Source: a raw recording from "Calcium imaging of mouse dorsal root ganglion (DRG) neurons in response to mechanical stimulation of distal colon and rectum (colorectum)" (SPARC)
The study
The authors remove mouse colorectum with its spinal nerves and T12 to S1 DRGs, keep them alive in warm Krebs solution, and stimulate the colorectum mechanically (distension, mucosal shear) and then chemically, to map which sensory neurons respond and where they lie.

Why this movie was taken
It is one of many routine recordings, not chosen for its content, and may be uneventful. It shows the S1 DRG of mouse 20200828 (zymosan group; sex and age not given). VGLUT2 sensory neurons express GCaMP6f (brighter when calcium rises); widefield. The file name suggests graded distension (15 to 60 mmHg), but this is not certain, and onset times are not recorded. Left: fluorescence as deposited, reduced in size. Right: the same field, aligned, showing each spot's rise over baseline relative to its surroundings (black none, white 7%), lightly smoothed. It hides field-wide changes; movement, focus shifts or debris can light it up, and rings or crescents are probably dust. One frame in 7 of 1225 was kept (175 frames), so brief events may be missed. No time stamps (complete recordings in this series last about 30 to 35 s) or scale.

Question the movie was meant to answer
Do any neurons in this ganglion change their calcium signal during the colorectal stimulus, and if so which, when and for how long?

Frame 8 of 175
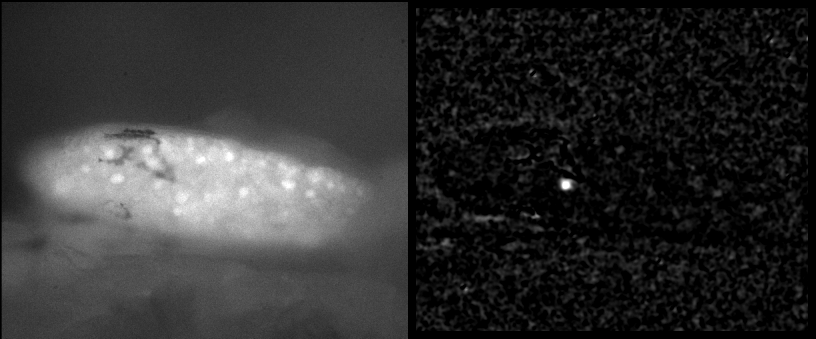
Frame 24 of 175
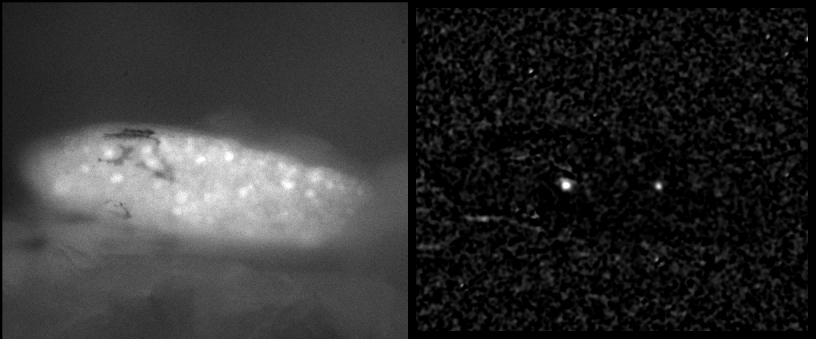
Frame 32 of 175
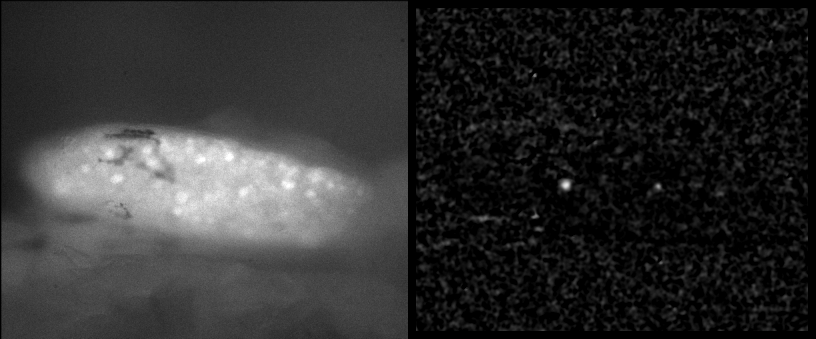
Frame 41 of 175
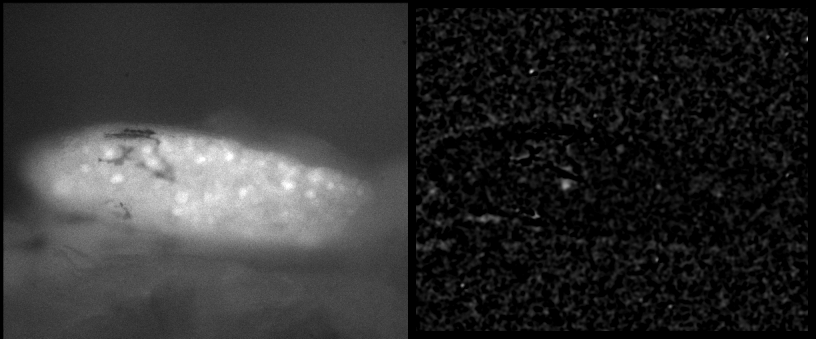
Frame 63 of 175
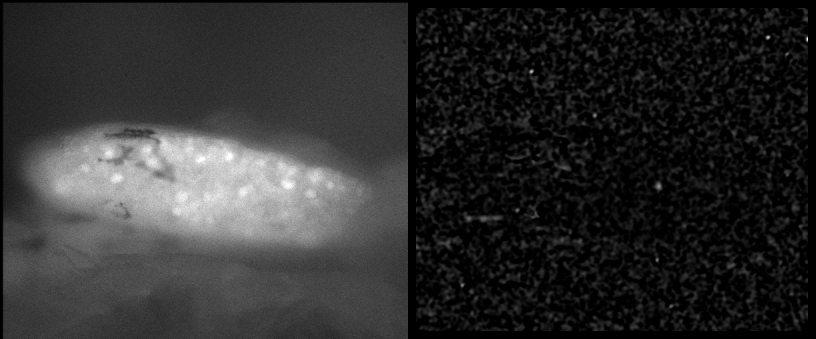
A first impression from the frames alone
One S1 neuron fires in all four probable distension steps, about as strongly in the first as in the last. Seen: the soma gains signal soon after each of four pulls on the ganglion (clear in frames 24, 50, 76 and 120) and is near noise in the pauses (frames 70, 105 and 142). The signal varies while the tissue holds still, so displacement alone cannot make it. Known: colorectal afferents include low-threshold stretch-sensitive types, and zymosan is used to sensitise them. Inference: the endings already respond well at the weakest step. This could reflect a low threshold, sensitisation, or a calcium signal dominated by a few spikes that does not grade with pressure. The unusual part is that the strongest pull adds little to the amplitude.

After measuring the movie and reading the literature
One gut nerve cell, four stretches, inconsistent answers
One nerve cell in a mouse sacral ganglion brightens during all four probable stretches of the bowel, about equally, but when the same cell is recorded a second time it rises clearly above its preceding activity in only two or three of the four, so the even response is probably irregular firing rather than a fixed property.

What cannot be tested comes first: pressure is not recorded, no S1 saline movie is available, and no shear movie of this ganglion was listed. Grading, sensitisation and exact afferent class are therefore open.

What is seen is one cell. In the main movie a small soma near the middle of the S1 ganglion brightens during four tissue displacements of about 25 kept frames, matching published 5-second steps. Its hold means are 5.9, 5.6, 4.5 and 5.5 %, against noise of 0.7 %, and a flat profile is not rejected. None of 15 bright neighbours follows it, and it flickers two to four times more than they do while the tissue is still. Movement is a poor explanation.

Two parts of the first reading fail. The pauses are not silent (4.5, 2.6, 1.9 %): they are about as long as one published calcium transient, so each step rides on the last. Measured from the preceding pause the increments are 6.3, 1.1, 1.9 and 3.6 %, and the profile falls or flattens with the area measured.

The evenness also does not repeat. In Lyr2 the same pixel gives 3.6, 8.0, 2.9 and 6.3 %, with activity before step 1 and in pauses; only two of four steps rise clearly above the preceding pause. This counts against a simple all-four-step responder as well, and I lowered that probability to 65%. Lyr2 is very probably a separate trial: both files share one camera's fixed pattern, and a bright cell in one file leaves no integrated light in the other, as a simultaneous defocused plane should. Weakly against that, dust jitter correlates at 0.22-0.24 and both traces have a small blip near frame 165, and the authors describe a two-camera mode.

The best explanation is a low-threshold distension-sensitive afferent firing irregularly. Published single spikes exceed 3.5 %, so a 5-8 % signal suggests few summed spikes; spikes were not resolved here, and this mechanism is inferred. Sampling one frame in seven may change peak sizes but cannot make step-locked means.

The laboratory already defines this type: low-threshold muscular afferents 'responded to all four distension pressure levels', and its earlier paper places colorectal cells in S1 without muscular-mucosal ones. Four other movies showed no convincing all-step cell, but they differ in ganglion or are dominated by movement. What remains new is the inconsistency of one cell across two trials, which is of modest interest. Full-rate traces with pressure, repeats and saline S1 cells would settle it.

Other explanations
1. Zymosan-sensitised ending saturating at the weakest step, about 7%. For: zymosan group; step 1 as large as step 4 in trial 1. Against: not reproduced in trial 2. Untested: no S1 saline movie, one cell, zymosan timing unknown.
2. Motion or focus artefact, about 3%. For: onsets coincide with displacement; some neighbours shift by up to 2.6 %. Against: none of 15 neighbours shows the pattern, the cell changes while the tissue is still, displacement grows with step while the signal does not.
3. Indicator saturation, about 6%. For: plateau in step 2 of Lyr2. Against: that step (8.0 %) exceeds all of trial 1, and 5-8 % is small. Grey-level clipping is not the cause in main (ROI maximum 250); Lyr2 reaches 255 at its brightest pixels, which could only understate it.
4. Ongoing activity unrelated to distension, about 10%. For: elevated before step 1 and in pauses of Lyr2; only 2 of 4 clear increments there. Against: quiet before step 1 in Lyr1, mostly quiet after step 4 in both, hold correlations above all circular shifts.
5. Two stacked neurons in simultaneous planes, about 4% after; it would remove the repeat-trial argument, not the response.

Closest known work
PMC7991386 (opened): same laboratory, stimulus and indicator; all-four-step responders are a named class. Differs: population classification, no step-amplitude comparison in the passages read.
PMC6513768 (opened, passages only): 791 colorectal neurons, same step protocol, 8.3% in S1, muscular-mucosal cells absent from S1, so an all-step S1 cell would be called LT-muscular. Its Fig. 3B caption suggests graded-distension traces. Differs: 100 frames/s; no zymosan mentioned in the passages read.
PMC13736343 (not opened, abstract): bladder low-threshold afferents sensitised to distension; a lead only.
Left as new: only the trial-to-trial difference of one cell, which is not surprising.

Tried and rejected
Left-panel registration first gave almost no motion because the panel was already aligned; border and dust were used instead. Shared light fluctuation as a test of simultaneity was indecisive; it was replaced by sensor-pattern and integrated-light tests, which favour separate trials. Clipping in main: rejected. Neighbour bleed or common motion: rejected. Cell 1 at (184,158) served as positive control: clearly detected, with an unrelated time course. Searches found no published flat or zymosan-sensitised S1 step response, in open titles and abstracts only.

Could the processing have produced it? The 1-in-7 sampling (about 0.2 s if the recording is about 35 s) can miss or clip single transients and so alter step peaks; it cannot create the step-locked means. Widefield projection mixes in haze, so dF/F depends on ROI size. The right panel subtracts a baseline and makes pauses look emptier than the left-panel signal. All numbers here come from the left panel, which is 8-bit, reduced in size and video-coded.

